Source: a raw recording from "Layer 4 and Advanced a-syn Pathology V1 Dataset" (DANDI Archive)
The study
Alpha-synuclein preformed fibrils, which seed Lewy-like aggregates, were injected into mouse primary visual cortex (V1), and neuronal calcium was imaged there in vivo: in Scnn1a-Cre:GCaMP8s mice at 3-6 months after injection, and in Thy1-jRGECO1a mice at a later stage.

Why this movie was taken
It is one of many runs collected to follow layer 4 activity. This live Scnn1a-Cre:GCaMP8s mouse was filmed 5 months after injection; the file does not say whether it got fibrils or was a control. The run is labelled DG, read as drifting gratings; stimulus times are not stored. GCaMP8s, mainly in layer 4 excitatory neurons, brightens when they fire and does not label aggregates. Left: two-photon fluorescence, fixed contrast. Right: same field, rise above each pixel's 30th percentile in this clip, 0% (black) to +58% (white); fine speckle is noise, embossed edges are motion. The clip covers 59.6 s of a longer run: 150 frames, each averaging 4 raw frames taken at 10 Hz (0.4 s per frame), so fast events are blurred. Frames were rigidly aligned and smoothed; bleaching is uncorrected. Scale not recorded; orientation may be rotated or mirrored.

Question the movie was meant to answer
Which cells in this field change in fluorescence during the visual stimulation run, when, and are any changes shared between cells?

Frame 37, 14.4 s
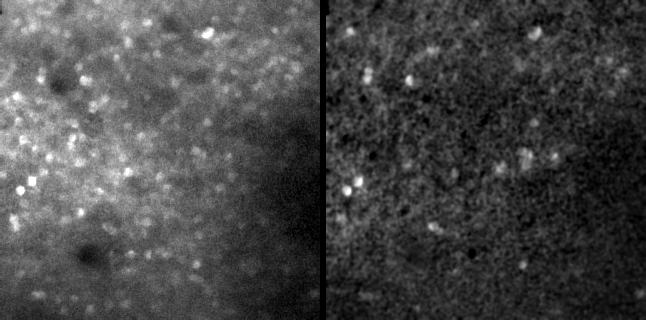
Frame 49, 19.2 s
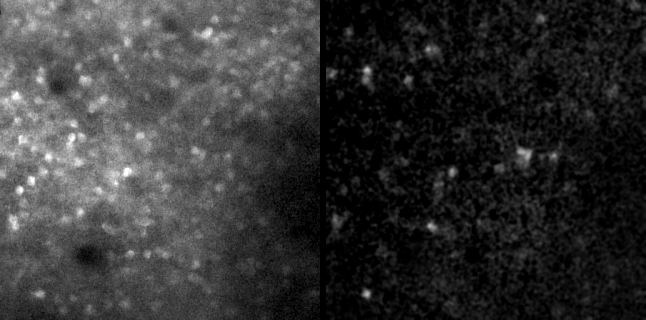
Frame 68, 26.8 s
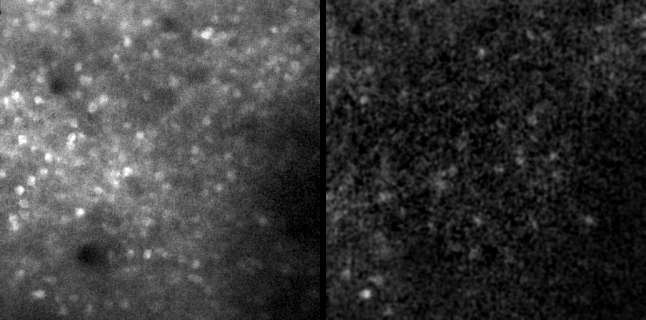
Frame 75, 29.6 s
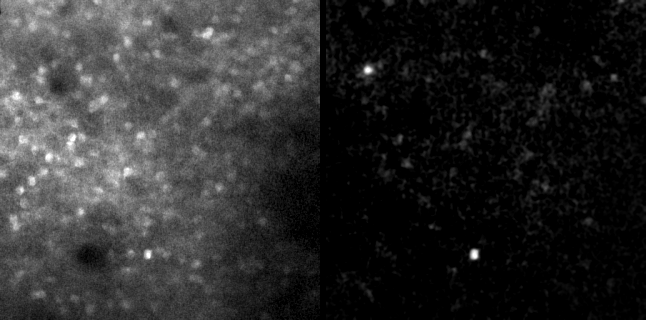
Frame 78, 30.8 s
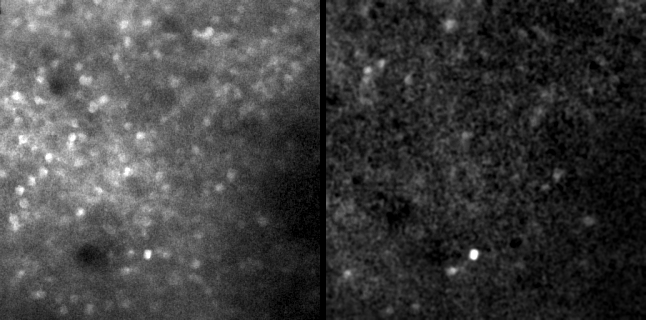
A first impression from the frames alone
Two close neighbouring sites seem to alternate: the pair is lit when the repeater is dark. In the sampled frames the pair is raised at 13.6, 15.2, 18.4, 19.2, 27.2, 28.8, 34.4, 45.6 and 46.0 s, when the repeater is dim or absent. At 18.4, 27.2, 34.4 and 45.6 s the repeater is a dark hole below its own baseline. When the repeater is bright (0.0, 4.8, 20.4, 23.6, 32.8, 47.6 and 56.4 s) the pair is weak or not visible; 16.8 s is a mixed case. The notes followed each site separately. Opposite preferred phases of the 4 s cycle (for example stimulus versus blank, or different gratings), or suppression of one site while the other is driven, could explain it. Axial displacement that trades two depths in and out of focus could also do so.

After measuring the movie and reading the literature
Two nearby visual cortex sites take turns
In a one-minute recording of mouse visual cortex, one neuron and a neighbouring pair of cells tend to brighten at opposite moments of a 4-second rhythm, and each also goes up and down with its own far-away cells, so the alternation more likely comes from different visual preferences than from the two sites suppressing each other.

What could not be tested comes first: stimulus times and directions are not stored, so tuning is inferred, and the other five movies do not show these cells, so this is one pair in one minute.

The two sites do take turns. At 9 of 10 pair peaks the repeater is at or near baseline; shifting its trace gives 3.8 on average and never 9. Neuropil-corrected traces correlate at about -0.47, in every third of the minute (-0.56, -0.51, -0.51), and 13 of 15 single cycles are negative. Uncorrected traces correlate at only -0.18, not significant by shifting, so the strength depends on correction; background sites given the same correction do not reproduce it. Both sites follow the field's 4 s rhythm, half a cycle apart: 0-0.4 s against 2.4-2.8 s. Some opposition (-0.38) remains after the average cycle is removed.

Is the opposition private to these neighbours? Distant cells chosen in one half of the clip predict each site in the other half, and removing them takes the held-out correlation from -0.53 to -0.10. When I imposed opposition directly on surrogate traces, the residual stayed near -0.33 and only 3.5% came as near zero. That favours shared, scattered groups. My other argument, that distant cells correlate oppositely with the two sites (r = -0.74), proved weak: imposed opposition gives -0.62 by itself. One half keeps -0.22, so a small local part remains possible. As a pair it is not exceptional: 43 pairs in the field are as negative as -0.45, and shifted traces give 44.

Could processing have made it? Averaging to 0.4 s blurs events but does not create a half-cycle offset. Clipping flattens the repeater's peaks (28% of its pixel-frames). The per-pixel baseline does create the 'dark hole': the repeater still outshines its neuropil 1.5-1.8 times, so the hole is no sign of inhibition. The 60 s excerpt limits the number of cycles to 15. Motion carries some 4 s rhythm, but shifts are 0.2 px, neighbouring somata change in both directions, and r stays -0.44 after motion and focus regressors; without a reference stack axial motion is not excluded.

Nearest known: visual ensembles with simultaneously active and inactivated neurons (PMC11015011), and intermingled orientation preferences in mouse V1 (PMC5078743). What is left is one more instance. The observation holds; the different-preference reading is supported indirectly; suppression and focus are not supported. Nothing here bears on fibril pathology, since injection status is unknown.

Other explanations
1. Chance pick among many pairs (about 15%). The value is in the most negative 0.1% (27 of 25,651 pairs), but shifted traces give 44 pairs at r <= -0.45 on average against 43 observed, and 4.5 consistent in all thirds against 7, maximum 9. As a pair it is not exceptional. 
2. Local suppression or competition (about 10%). For: residual -0.38 after the cycle mean. Against: small cross-validated residual and surrogate result; near antiphase pairs no commoner than far ones (5.8% vs 5.7%).
3. Neuropil over-subtraction as the sole cause (about 5%). For: uncorrected r is weak and not significant. Against: the sign is the same at every coefficient and dummy sites do not show it; the sites alternate by eye in single frames.
4. Axial or lateral motion (about 5%). For: lateral shift has 4 s power 28x neighbours, sharpness 18x and vessel contrast 18x; sharpness correlates +0.31 with REP and -0.53 with the pair, though sharpness also depends on which cells are lit. Against: shifts 0.2 px SD; vessel-core ratio 0.468 vs 0.475 (SD 0.013); neighbouring somata change in both directions; partial r -0.44 after motion and focus regressors. No reference stack, so not excluded.
5. Fibril pathology: untestable, injection status not recorded.

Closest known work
Nearest: PMC11015011 (passages read): two-photon imaging of visual cortex in awake mice; each visual ensemble has co-activated 'onsemble' and simultaneously inactivated 'offsemble' neurons, spatially heterogeneous. Same: scattered groups that are up while others are down. Differs: stimulus-labelled, 12 mice, no fibril study. Left as new: only this one instance in a Scnn1a-Cre:GCaMP8s field.
PMC5078743 (passages read): salt-and-pepper mixing of preferred orientations in layers 2/3 to 5 of mouse V1. Same: it predicts neighbours with different preferences. Differs: tuning maps, no alternation in time.
PMC7092962 (passages read): about 90% of layer 4 neurons respond to drifting gratings. Differs: no opposed pairs in the passages read.
PMC4525018 (passages read): V1 pairs with negative grating-response similarity exist. Differs: not alternation in time.
PMC10774145 (passages read): photoactivated ensembles suppress cells beyond 30 um. A lead for the suppression rival; causal and calibrated, unlike this clip.
PMC8643497 (passages read): fibril-seeded cortex shows raised pairwise correlations during whisking; different area and question.

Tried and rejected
Duplicate frames: none. Matching the cells in other movies: none found. Motion and focus regressors: opposition remains, -0.44. Neuropil coefficient 0 to 1: sign stable, size not. Population components removed: -0.23 to -0.54 depending on number. Enrichment of near antiphase pairs in this field: none. Distant-cell correlation of -0.74 as proof of shared groups: rejected, because imposed opposition gives -0.62 on average. Repeat of a stimulus sequence in population lag correlations: none clear in 60 s, so directions could not be recovered.

